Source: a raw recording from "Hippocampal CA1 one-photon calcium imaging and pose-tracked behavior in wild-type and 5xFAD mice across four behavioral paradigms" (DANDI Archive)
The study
An open collection of one-photon miniscope recordings from dorsal hippocampal CA1 of wild-type and 5xFAD (Alzheimer's model) mice in open fields and a contextual fear task, some given the NMDA-receptor blocker MK-801. It was made for asking how CA1 cells represent place, movement, objects and context across days, genotypes and treatments.

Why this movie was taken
One recording of many, not chosen for what it shows. Wild-type male F36, 12 months, freely moving, is back in a chamber explored 14 days earlier and where 7 days earlier it got a footshock, then MK-801 (0.3 mg/kg). No shock or injection today. Neurons express GCaMP6s (brighter when calcium rises), seen through a GRIN lens. Left: fluorescence, fixed contrast. Right: local dF/F above each pixel's 30th percentile, diffuse background removed, black 0 to white +20.9%; field-wide changes show only on the left. Pixels 2.5 µm; 178 frames, each averaging 10 raw frames (about 0.34 s), so fast events are blurred; rigid motion correction. The clip (0-59.43 s) starts 7 s into the session. The mouse is not visible; scored freezing: 0.0-0.8, 2.9-4.7, 7.7-17.5, 18.0-53.7 s; the body motion index is highest after 54 s.

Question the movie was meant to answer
Which CA1 cells change in calcium signal, where and when, and does this relate to freezing or movement?

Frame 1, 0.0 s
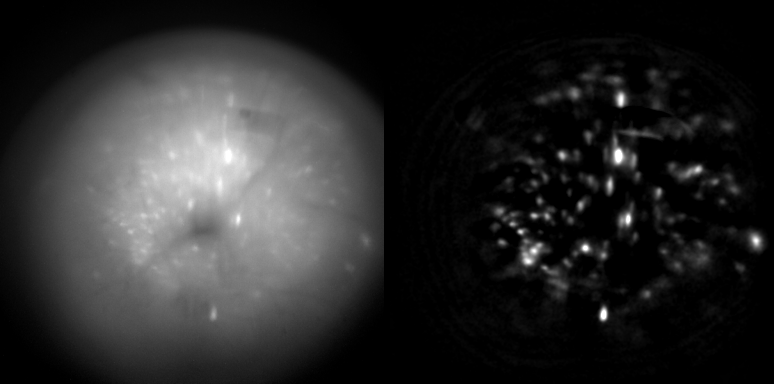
The pyramidal neurons of dorsal CA1 take input from CA3 and entorhinal cortex, and in a moving mouse sparse subsets fire as place cells, so that the active combination represents position and context. Spikes open voltage-gated calcium channels, and GCaMP6s reports the calcium rise with a decay of about a second or more, making each bright soma a slow record of recent spiking, often a burst. The CAG promoter is not restricted to pyramidal cells, so calling a given spot pyramidal rests on their number in this layer. Freezing normally removes much of the locomotion-linked theta drive, leaving room for sharp-wave ripples, which calcium imaging cannot resolve. Here the mouse re-enters a chamber paired with shock a week ago; MK-801 followed that shock and should have cleared by now, though it may have altered consolidation of the memory.

At the start many CA1 cells already sit above their own low calcium level: dozens of soma-sized spots, a few very bright, with a dense cluster on one flank of the field. The mouse is scored as freezing, but given the sensor's decay this calcium probably includes spiking from before the clip, perhaps during movement. The broad glow in raw fluorescence is mostly out-of-focus tissue, and the dark branching lines are probably vessels. The thin arcs and sharp edges near one dark patch follow the outline of that shadow, which points to something in the light path rather than to neuronal firing.

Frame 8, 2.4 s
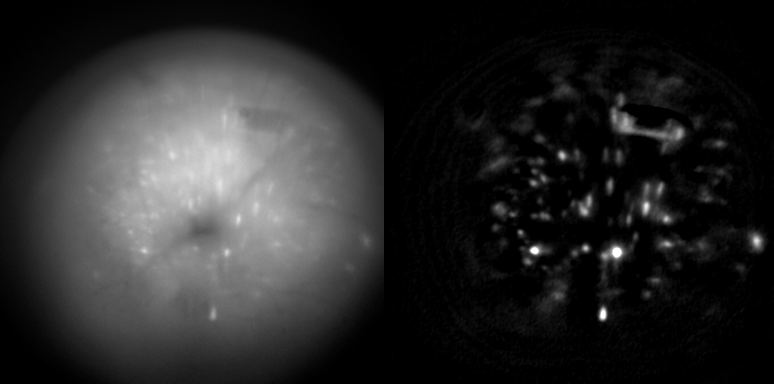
CA1 is handing activity from one subset of pyramidal cells to another as the mouse leaves its scored freezing bout at 0.8 s. The brightest soma, beside the dark patch, dims by about 1.3 s without re-firing, a fall compatible with GCaMP6s decay after an earlier burst, and the crowded flank cluster also loses much of its initial signal. One cell within that cluster then brightens by 1.3 s and stays high. By 2.4 s a small group has risen beside the central vessel region. Below the dark zone, well away from that group, a soma that was dark at 1.7 s starts to rise at 2.0 s and is among the brightest at 2.4 s, probably a burst spanning those two frames.

These opposite changes among cells argue against a simple focus shift. Sequential place-cell recruitment during movement could explain them, but without the mouse's position this is a guess. Two cells, at the lower and lateral edges, stay bright, so their calcium does not follow this change. The dark patch slides while neighbouring somata hold their places, so its bright rim is an uncovered edge rather than firing.

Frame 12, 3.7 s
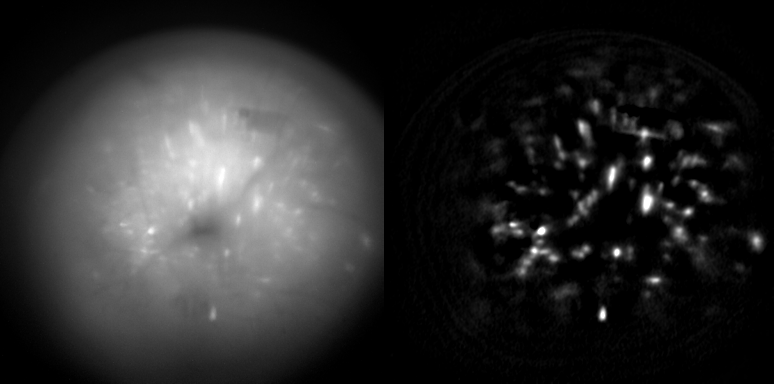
CA1 recruits a new set of pyramidal cells as the mouse enters its second scored freeze at 2.9 s. One cell on the lateral side fires first, jumping to bright within a frame at 2.7 s, before the freeze, then fading. A cell already active beside the central vessel surges at 3.4 s. A neighbour above it, an elongated source across the vessel and a soma in the flank cluster also climb through 3.7 s, with several weaker cells around them. These late rises begin or grow after freezing onset, so GCaMP6s decay alone cannot explain them; immobility has not silenced CA1, and fresh rises in fact come more often than in the seconds just before. Ripple-associated firing, or coding of the current place or context, could drive them, but this movie cannot separate these.

The soma that burst at 2.4 s shrinks and dims, consistent with calcium clearance, while the lower-edge cell stays bright. The vessels nearby do not shift measurably, so the beaded band at 3.0 s is probably a row of active cells. The fading rim of the dark patch belongs to that shadow.

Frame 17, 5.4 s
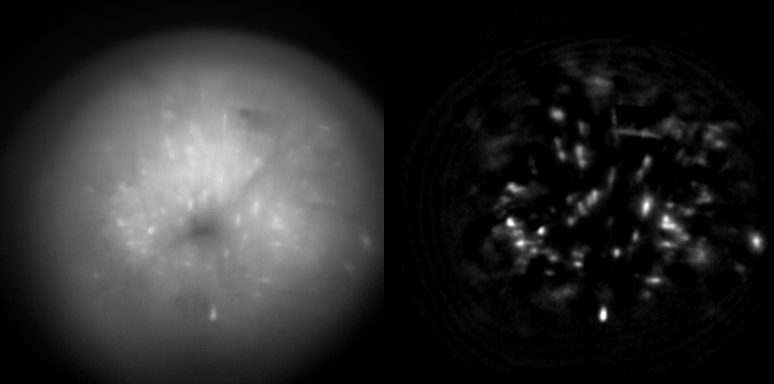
CA1 lets one freeze-linked set of pyramidal cells decay, then recruits another just after the mouse leaves its freezing bout at 4.7 s. The elongated source across the vessel, the soma above the vessel cell and the flank-cluster soma, which rose late in the previous interval, fade progressively by 5.0 s, as expected if bursting stopped and calcium was being cleared. The vessel cell also dims but stays bright. Recruitment continued during the freeze: a new soma near the upper margin appears at 4.4 s and persists, and a blurred, probably deeper source brightens on the lateral side.

At 5.4 s, a tight group lateral to the vessel cell jumps within one frame, and cells in the opposite flank cluster rise with it. Resumed movement or sensory input could drive this shared onset, but one transition cannot establish that. At 5.0 s the dark patch shifts and thins, lighting its rim, but the cell layer stays registered to within about 2.5 µm, so the beaded band that brightens then can still be cells firing. The lower-edge and lateral-edge cells remain bright throughout.

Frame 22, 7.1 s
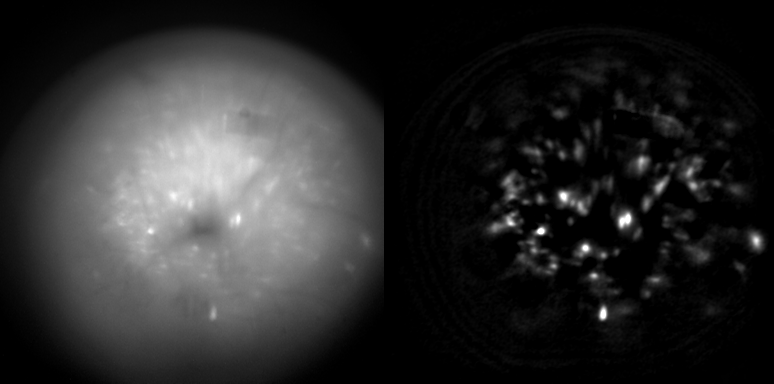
CA1 passes activity to another set of pyramidal cells while the mouse stays out of freezing, before the bout scored at 7.7 s. The tight group that rose at 5.4 s fades over the next second or so, as expected if its cells fired briefly and then cleared calcium. Non-freezing alone therefore does not sustain their firing; a passing place or sensory input is possible. The vessel cell also declines, mainly after 6.0 s.

A flank-cluster soma peaks near 6.0 s and stays high. Next, two touching sources between the central dark zone and the vessel cell climb from 6.4 to 6.7 s and remain bright, also in raw fluorescence, suggesting repeated spikes or a burst in neighbouring cells. By 7.1 s a soma on the opposite side of the dark zone jumps, one below it peaks, and sources along and beyond the vessel strengthen. Their staggered onsets argue against one synchronous event. Raw fluorescence climbs across the whole field over the same second, while the body motion index is at its highest so far, so movement-linked calcium in neuropil and out-of-focus cells may be rising too. The lower-edge and lateral-edge cells stay bright.

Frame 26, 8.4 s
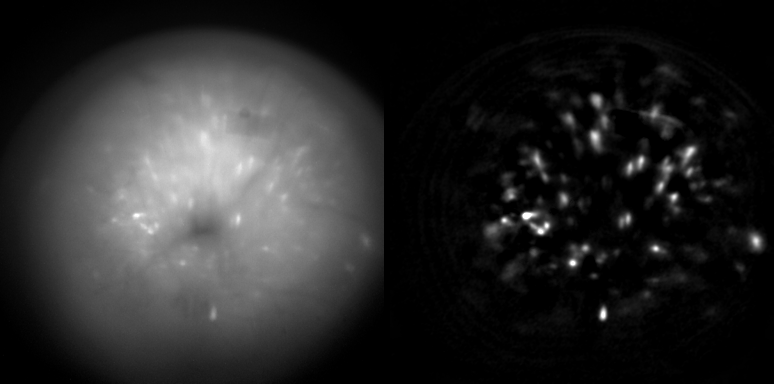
CA1 switches to a new, widespread set of pyramidal cells around the start of the third freeze, scored at 7.7 s. The change begins before it: at 7.4 s the soma across the dark zone and the vessel source peak, while a neighbour of the vessel cell and a streak-like source above the flank cluster rise. At 7.7 s, two sources beside the dark patch, a soma below the dark zone and two on the lateral side jump together, suggesting brief shared drive. A ripple or stopping-related input could supply it, but 0.34 s frames cannot tell.

Inside the freeze, firing becomes more local. The long-active flank-cluster soma gains a bright neighbour at 7.7 s, then another soma climbs from 8.1 to 8.4 s to become among the brightest, also in raw fluorescence, so it is probably spiking repeatedly during immobility. Meanwhile the touching pair near the dark zone and the 7.4 s cells fade as calcium clears. The lower-edge and lateral-edge cells remain bright across this transition too.

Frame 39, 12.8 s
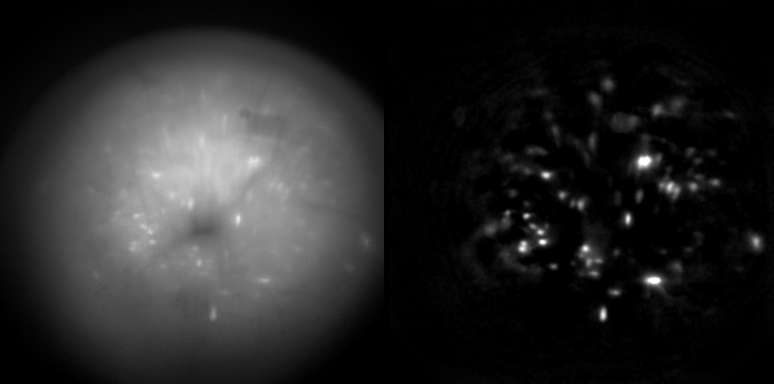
CA1 keeps recruiting pyramidal cells deep into the third freeze, after first letting most of the set active at its onset run down. From 8.4 to 9.7 s many somata dim together, including the bright flank-cluster cell, consistent with reduced firing and calcium clearance. Against that quiet background a soma beside the dark zone jumps at 9.7 s, dips, then brightens again through 12.1 s, so it probably fired at least twice.

Fresh activity follows in steps. Flank-cluster neighbours rise by 11.4 s, a touching pair beside the central vessel flares at 12.1 s, a group below the dark zone rises, and an isolated lower soma jumps at 12.4 s. These rises come 2-5 s into immobility, so they are not leftovers of movement. Their staggering favours successive small ensembles, perhaps partly ripple-driven, over one shared event.

At 10.7 s many modest rises appear around the vessel as raw fluorescence brightens over the whole field by about 7%. The body motion index for 10-12 s is 23, against 10 in the two seconds before, so a small movement or arousal within the scored freeze may have accompanied them. The dark patch slides at this time, but the cells stay in place.

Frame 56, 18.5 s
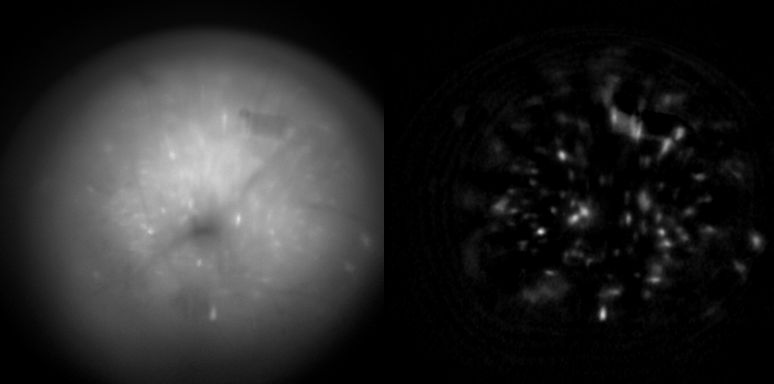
CA1 shifts activity into the flank cluster late in the third freeze, then to cells nearer the dark zone around the brief break at 17.5-18.0 s. The bright vessel pair dips around 14 s, brightens again by 14.4-15.1 s, then falls quickly, so it probably fired in at least two bouts. The isolated lower soma declines over about 3 s. Meanwhile a soma beside the dark zone rises by 13.8 s while its neighbour dims. Different flank-cluster cells then light up as a chain by 14.8-15.4 s; one dominates at 17.5 s. By 18.5 s most have faded, while a compact group between cluster and dark zone and a soma above it, first visible at 17.8 s, rise. The break could have triggered that switch, but sampling cannot establish it.

Weak cells near the dark zone vanish around 15.4-16.5 s and return by 17.5 s. The dark patch also changes then, but the cell layer does not shift, so a lull in firing explains this better than displacement. The lower-edge and lateral-edge cells no longer hold steady: both have been dimming smoothly since about 12 s, unlike the steps of the cells that fire.

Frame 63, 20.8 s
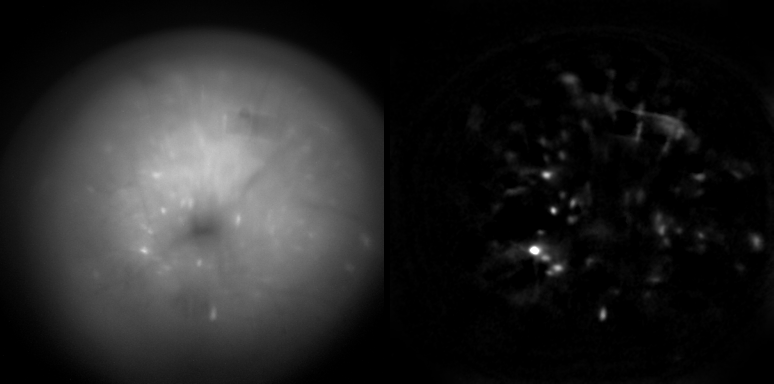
CA1 narrows from scattered firing to a few strongly active pyramidal cells as the fourth freeze, begun at 18.0 s, settles in. The sources above about 8% dF/F fall from roughly 18 at 18.8 s to 10 at 20.8 s. A lateral group surges first, peaking near 19.1 s, while a soma between the flank cluster and dark zone rises and stays lit. Most of the lateral group and the compact group highlighted earlier then fade over 1-2 s, as expected if spiking falls and calcium is cleared.

Against this decline, a row at the lower border of the flank cluster starts weakly at 20.1 s. One of its somata jumps to the top of the scale at 20.5 s, together with a separate soma above, and holds at 20.8 s. The jump also shows in raw fluorescence, so it is probably a strong burst or repeated spiking, well after movement stopped. Ripple-associated drive or a cell tuned to this location could both explain it.

The dark patch's rim reshapes abruptly at 19.5 s, but the cells keep their places, so the loss of weaker cells is probably reduced firing. The lower-edge and lateral-edge cells keep fading together, to about half their early dF/F.

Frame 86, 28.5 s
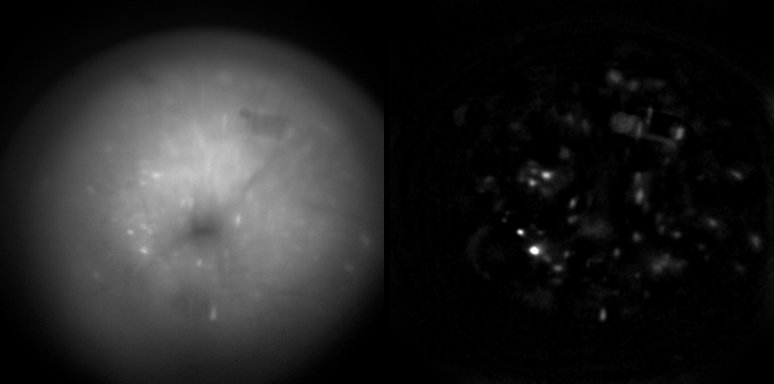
CA1 passes activity out of the flank cluster and back again while the mouse stays in the fourth freeze, so this turnover needs no scored locomotion. The strong lower-border soma remains bright through 24.8 s, far longer than one short burst would explain. It dims by 25.9-27.2 s and is back at the top of the scale by 28.2-28.5 s, probably a renewed bout of spiking. The separate soma above it fades over about 2 s, whereas the soma between cluster and dark zone, lit since 18.8 s, holds until about 24 s.

Meanwhile the cell below the dark zone that burst at 2.4 s jumps again by 23.5 s, a soma beside the dark zone climbs to a peak at 24.8-25.5 s, and its neighbour follows at 25.5-25.9 s. These decline as a flank-cluster cell saturates from 26.2 s and a small group above it lights up by 28.5 s. Successive ensembles, perhaps ripple-driven, fit this better than one shared event.

At 25.2-25.9 s the dark patch slides by about 60 µm and back while the cells stay registered, so its bright band is not firing. Brain motion of that size would have carried the cells along; a loose shadow in the light path fits better. The lower-edge and lateral-edge cells have faded to about a third of their early dF/F.

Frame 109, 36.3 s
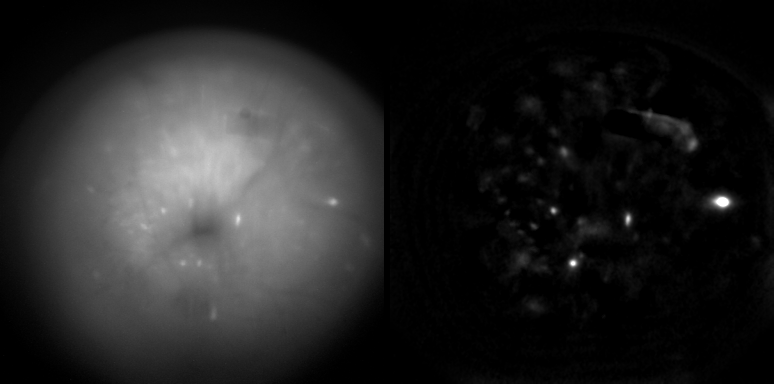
CA1 goes from modest activity in many cells to a few intensely active pyramidal cells while the mouse stays in the fourth freeze. The flank cluster's renewed bout is short: its lower-border soma dims by 29.9 s, as two neighbours beside the dark zone flare. By 31.2 s that pair has faded and many weaker cells near the dark zone and central vessel are up. At 33.6 s activity favours a chain in the flank cluster and a soma between it and the dark zone. The body motion index rises to 17 in 32-34 s, against 3-7 around it, so slight movement may have accompanied part of this broader spell.

By 34.6 s a lateral soma, weakly active at 31.2 s, saturates the scale, and by 34.9 s the inner cell of the pair fires again. The lateral cell stays saturated at 36.3 s, probably after a long burst, while a soma below the dark zone jumps. All three show in raw fluorescence. The dark patch slides without moving the cells, so the loss of weak cells is probably real quieting.

The lower-edge cell ends its slow fade by nearly vanishing from dF/F while remaining visible in raw fluorescence, so its earlier persistence need not mean sustained firing.

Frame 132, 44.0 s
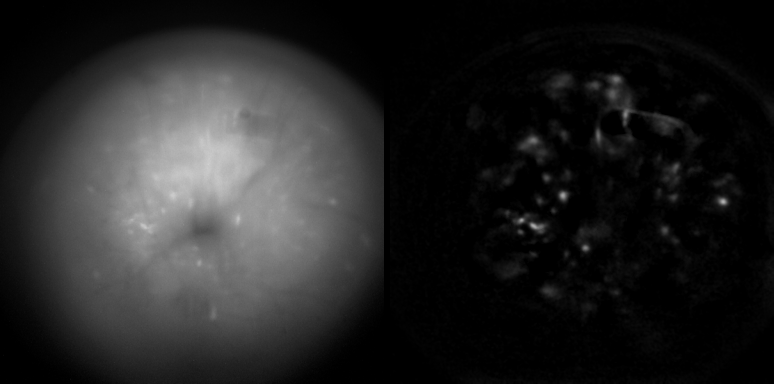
CA1 lets its strongest cell run down, then re-engages the flank cluster while the mouse stays frozen. The lateral soma, saturated through about 39 s, declines gradually yet is still lit at 44.0 s. That is slow for clearance after one burst, so it probably kept spiking at a falling rate. In contrast, the soma on the lateral side of the dark zone dims by 37.6 s, flares at 40.3 s and is nearly gone by 42.6 s, which fits a brief renewed burst. The cell that jumped below the dark zone fades as a neighbour about 50 µm away brightens weakly near 38 s and strongly at 40.6-41.0 s, so nearby cells fire separately. Few other cells are active; fresh rises are rarer here than at any earlier time.

By 44.0 s a chain of flank-cluster somata and a soma above it brighten, with weaker cells between the vessel and the lateral soma. The chain also shows in raw fluorescence, supporting real firing, perhaps driven by ripples. A source at the end of the dark patch brightens at 42.6-43.3 s; it lies where the shadow's edge moves, so it may have been uncovered rather than fired.

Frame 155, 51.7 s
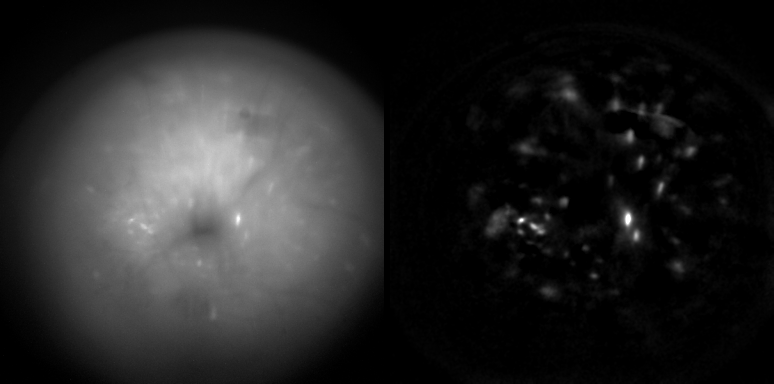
CA1 fires in two rounds separated by a quieter spell, all within the fourth freeze. Around 45 s pyramidal cells in four places are bright together, but they get there in turn: a flank-cluster soma climbs from 43.6 s to a peak at 44.7 s, one lateral to the dark zone jumps at 44.7 s, one below it at 45.0 s, and an elongated source beside the vessel peaks at 45.3 s. This order over half a second or more argues against a single ripple, though several could contribute. The vessel source dims sharply by 46.7 s while the other three fade more slowly, so their spiking or calcium clearance differs. A flank-cluster soma stays lit through the 49.0 s lull, when only two or three sources are strong.

The vessel-side population then restarts: one source rises at 50.4 s, and by 51.7 s a soma beside the dark zone saturates in dF/F and brightens in raw fluorescence, with a close neighbour and the flank chain also up. This precedes the scored end of freezing by 2 s, but the body motion index for 50-52 s is 16, after about 3 or less since 40 s, so small unscored movements may already have begun. In immobile head-fixed mice, whisker movement comes with more theta, fewer ripples and stronger in-field place-cell firing [PMC13400744].

The dark patch changes again, but the cells stay registered, so the lull is real quieting.

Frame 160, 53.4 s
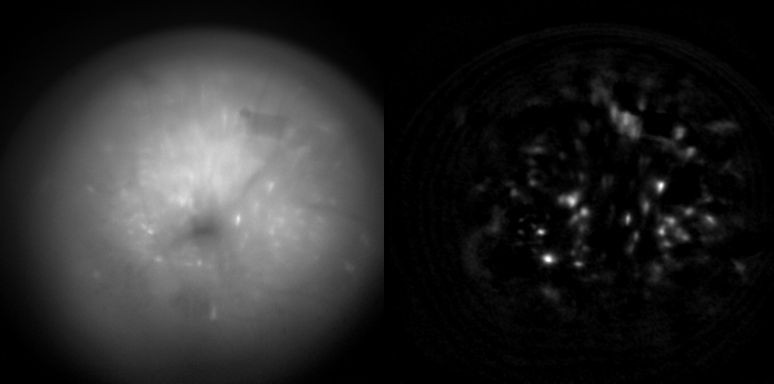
CA1 swaps its late-freeze set for a broader population just before the fourth freeze is scored as ending at 53.7 s. The soma beside the dark zone, saturated at 51.7 s, dims steadily over about 1.5 s, as expected if its burst ended and calcium is being cleared. The flank chain also fades after 52.4 s, with one of its somata outlasting the rest.

New activity builds in steps. A soma just below the vessel source rises at 52.4 s, and weak lateral cells appear at 52.7 s and strengthen through 53.4 s. An isolated soma below the flank cluster jumps at 53.1 s and holds, probably a burst. A group between cluster and dark zone then intensifies, and the vessel source surges at 53.4 s. Several also show in raw fluorescence, which climbs over the whole field as well.

This recruitment could reflect arousal, movement preparation or small unscored movements, which the raised body motion index since 50 s makes plausible; a ripple is less likely to explain rises spread over a second. The dark patch shifts at 52.4 s over cells that stay in place, so the haze beside it is an uncovered edge.

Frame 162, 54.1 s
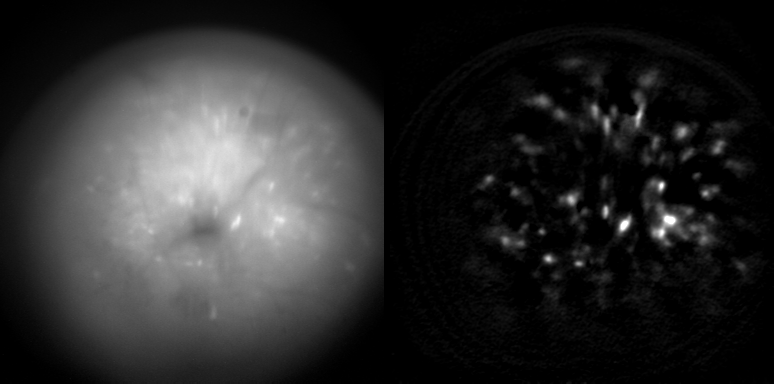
CA1 shifts activity into the lateral group and to the edge of the dark zone as the mouse leaves its long freeze at 53.7 s. The lateral somata, already rising before that moment, brighten modestly, then two surge by 54.1 s, one saturating dF/F. A source beside the dark zone saturates in the same step; its slight offset from the soma lit at 53.4 s suggests a close neighbour has joined or replaced it. Both sites also brighten in raw fluorescence, so strong bursts are likely. Meanwhile the isolated soma below the flank cluster and the group between cluster and dark zone dim as calcium probably clears.

The change is not confined to these cells. Compared with the later part of the freeze, raw fluorescence is up by about 14-20% in most of the field and 36% around the lateral group, as expected if neuropil and out-of-focus cells are also more active. Movement-linked theta drive or a renewed place signal could explain the surge, but one transition cannot prove it. The dark patch blurs at 54.1 s, yet isolated somata keep their width and vessels stay within 2.5 µm, so a focus shift is unlikely to account for the new cells.

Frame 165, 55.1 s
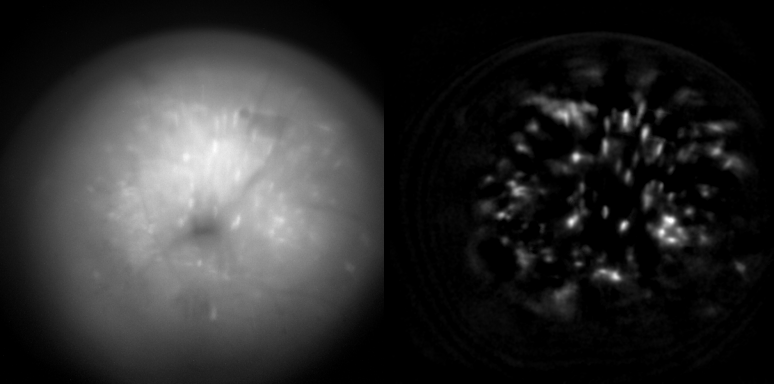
CA1 broadens from a few bursting pyramidal cells to many moderately active ones as body motion climbs steeply. The soma beside the dark zone and the saturated lateral soma decline from 54.4 s, as expected when bursts end and calcium clears, while a close neighbour in the lateral group rises by 55.1 s. By 54.7 s a soma between the flank cluster and the dark zone, another above it and one below the dark zone have jumped. All hold at 55.1 s, and the last gains an adjoining source, so these are probably new bursts. Flank-cluster cells rise more modestly.

Sources above about 8% dF/F now number near 30, against about 14 in the last seconds of the freeze and 5 at 40-50 s. Raw fluorescence is brighter across the field too, which could reflect movement-linked calcium in neuropil and out-of-focus cells. Straight edges near the dark patch at 54.4 s mark that shadow's movement, but cells and vessels elsewhere stay registered to about one pixel, so the breadth of recruitment is largely real; a slight focus change may add some of the haze toward the upper margin. Theta or place-related drive remains a plausible guess for the discrete somata.

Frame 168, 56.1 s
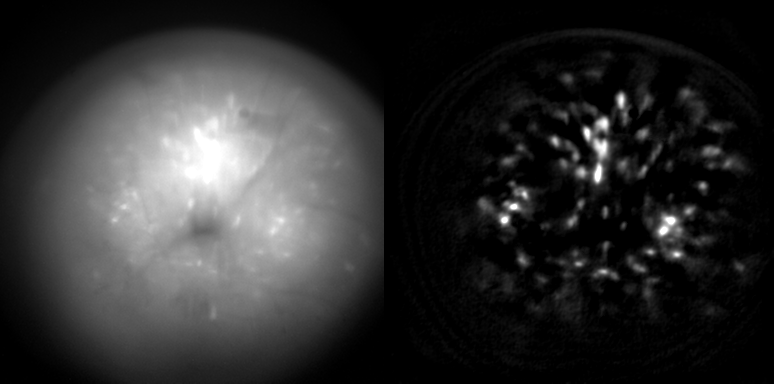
CA1 concentrates activity in three places as body motion reaches its highest range. In the flank cluster, several pyramidal cells climb together at 55.4 s. By 55.7 s two neighbours saturate dF/F and hold, also standing out in raw fluorescence, so strong bursts are likely. A column of elongated sources between the dark zone and the upper margin builds in steps: one brightens at 55.4 s, and another below it appears at 55.7 s and saturates at 56.1 s. In the lateral group a soma saturates at 56.1 s beside one already bright. Meanwhile the somata between cluster and dark zone, beside the dark zone and below it fade as calcium clears.

Raw fluorescence around the column surges into a broad glow by 56.1 s, but the rise is not confined there. Compared with the later part of the freeze it is up by about 36% at the column and 41% at the lateral group, on top of 20-25% almost everywhere, even at the edges where few cells are in focus. The local excess favours nearby neuropil and out-of-focus cells. The shared part may be widespread calcium linked to movement, though a field-wide optical change is not excluded; more blood would be expected to darken the field. Movement-related or place drive remains a guess.

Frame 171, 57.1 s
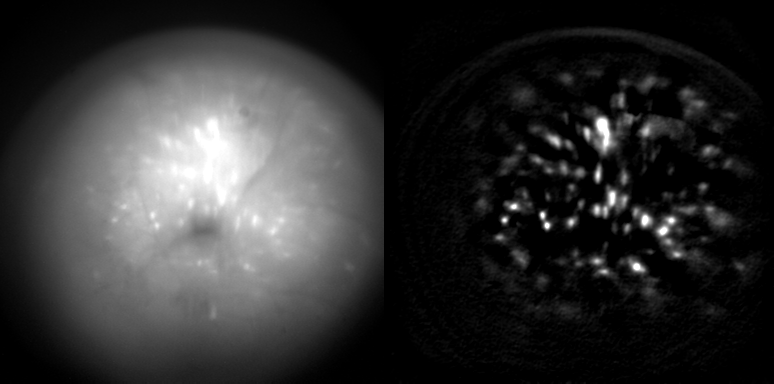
CA1 spreads activity inward from the saturated pairs on the two sides toward the dark zone, while the body motion index is at its peak (258 for 56-58 s). At 56.4 s a new soma jumps on each side of the zone, and a third source rises below it on the lateral side. All three hold through 57.1 s, and one gains a close neighbour at 56.7 s. They also stand out in raw fluorescence, so bursts or repeated spiking are likely. Meanwhile the flank-cluster pair dims, and one of the lateral pair fades faster than its partner, so firing or calcium clearance differs between neighbours.

At 57.1 s several sources just above the dark zone appear within one frame, as the raw glow extends down to them. The neighbouring somata stay registered, which favours real, closely timed activity, though a local focus shift could contribute. Higher in the column, the top source strengthens as the lower one dims. The sharp-edged haze beside the dark patch comes from that shadow sliding. Shared theta-linked drive or a place signal remains possible.

